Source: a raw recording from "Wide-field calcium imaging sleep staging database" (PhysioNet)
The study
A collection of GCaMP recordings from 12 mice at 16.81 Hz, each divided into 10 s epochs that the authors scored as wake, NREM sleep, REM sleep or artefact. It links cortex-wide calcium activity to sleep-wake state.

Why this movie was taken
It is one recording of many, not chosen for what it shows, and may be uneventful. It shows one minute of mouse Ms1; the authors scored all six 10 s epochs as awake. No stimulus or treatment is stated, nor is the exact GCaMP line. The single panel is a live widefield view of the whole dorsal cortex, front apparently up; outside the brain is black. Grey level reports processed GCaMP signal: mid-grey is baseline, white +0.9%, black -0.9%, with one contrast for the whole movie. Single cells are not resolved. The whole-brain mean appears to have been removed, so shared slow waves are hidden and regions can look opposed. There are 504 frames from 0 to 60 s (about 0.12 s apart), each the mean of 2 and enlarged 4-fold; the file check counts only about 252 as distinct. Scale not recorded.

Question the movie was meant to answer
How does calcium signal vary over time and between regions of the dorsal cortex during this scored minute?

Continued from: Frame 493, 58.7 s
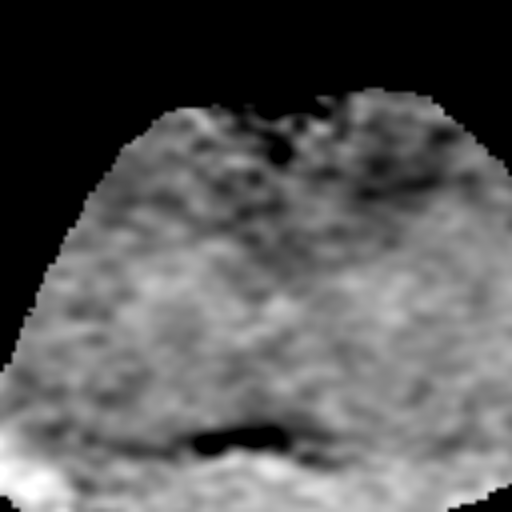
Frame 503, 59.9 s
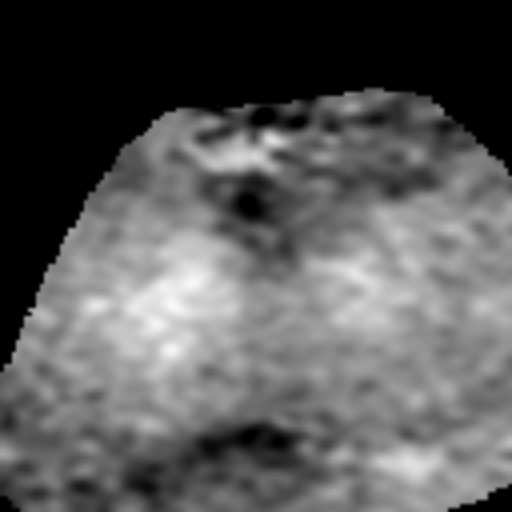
Neurons in both central-lateral cortices, probably sensorimotor limb areas, are recruited again just as the recording ends. The modest paired rise of 58.6 s has gone by 59.0 s. GCaMP then climbs steeply on the left by 59.6 s, peaks near 59.8 s at about 0.6% and is already falling at 59.9 s; the right reaches about 0.4% at 59.9 s. In the last image both have declined, so calcium clearance has probably begun to exceed entry, although most of the decay falls beyond the recording.

The rear edge changes just ahead of the burst: at 59.5 s the left margin has lost its high signal and a bright patch has appeared on the right, much as at 12.9 s, and most of the left rise follows within 0.25 s. A body movement that shifts the brain and then drives limb feedback would explain this order, although GCaMP's lag means firing could have begun with the shift.

Medial frontal cortex, low since the weaker recruitment at 58.6 s, stays low between the two events and deepens along the midline during this one, while the right frontal part eases. Frontal lowering again goes with sensorimotor recruitment but outlasts the rise itself, which fits a shared behavioural drive, brain displacement or blood-volume change at least as well as suppression by the burst.

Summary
In this awake mouse, cortical areas linked by thalamic and callosal axons shift between near balance and brief, regionally distinct activity. GCaMP reports calcium pooled across many neurons, relative to a removed brain-wide mean. Most cortex stayed near baseline until about 12.5 s. Left central-lateral cortex, probably sensorimotor limb areas, then rose near 12.9 s, burst beyond the display limit at 17.4 s and rose again at 20.0 and 59.8 s, each time with a weaker right partner. Smaller paired rises came at 27.9, 41.2 and 58.6 s, the 41.2 s event spreading over posterior-lateral cortex. Rises that could be followed faded within about 0.2 to two seconds, fitting reduced firing and calcium clearance. The same areas also fell together, near 23 to 24.5 s and from about 43 to 46 s, with a longer low on the left. Medial frontal cortex fell with or shortly after these rises and outlasted most of them, but also dipped alone near 10, 16, 31 and 34 s. Signals at the rear edge and midline probably mix sinus blood volume with brain movement; the fine far-frontal spots look mostly like imaging noise.

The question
The movie answers partly. Within one minute scored entirely awake, signal varied by region and in time: central-lateral bursts lasted from a fraction of a second to about two seconds, medial frontal dips about half a second to two seconds, and central-lateral lows several seconds. Matching areas usually changed together but unequally: in the larger bursts the right rose about half as much as the left, or less. At 41.2 s the rise lay farther back and was more even. Mean removal hides shared activity and can make regions look opposed, though the largest visible burst would lower other areas by only about 0.1%, far less than the frontal falls. Brain movement and blood absorption confound the edges. One minute of wakefulness cannot show how these patterns differ in sleep.

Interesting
1. Left sensorimotor cortex was repeatedly recruited more strongly than the right, and a burst in another awake minute from this mouse was left-weighted too. This could reflect right-limb use or feedback, or uneven imaging. I am fairly confident of the asymmetry, but not of its cause. Limb video or EMG, plus controlled stimulation of each limb, would test it.

2. Medial frontal cortex fell with sensorimotor rises, sometimes in the same 0.1 s step and sometimes up to half a second later, yet dipped near 31 and 34 s with no rise and no rear-edge shift. It may combine a shared drive, such as arousal or movement, with fluctuations of its own, blood volume or displacement. I am confident that the dips recur, less that they are neuronal. Recordings without mean removal, with haemoglobin-sensitive reflectance, pupil tracking and local electrodes, would separate these.

3. Rear-edge shifts accompanied the sensorimotor rises. The edge changed with the rise or up to about 0.2 s ahead of it at 12.9, 17.4, 27.9, 58.6 and 59.8 s, and a new edge pattern begun near 41 s held until 58.4 s. One body movement may displace the brain or sinuses and drive limb feedback. I am fairly confident of the association, but not that movement came before firing, because GCaMP lags. Motion tracking, a calcium-insensitive fluorophore and event-aligned averaging over the full recording would test it.

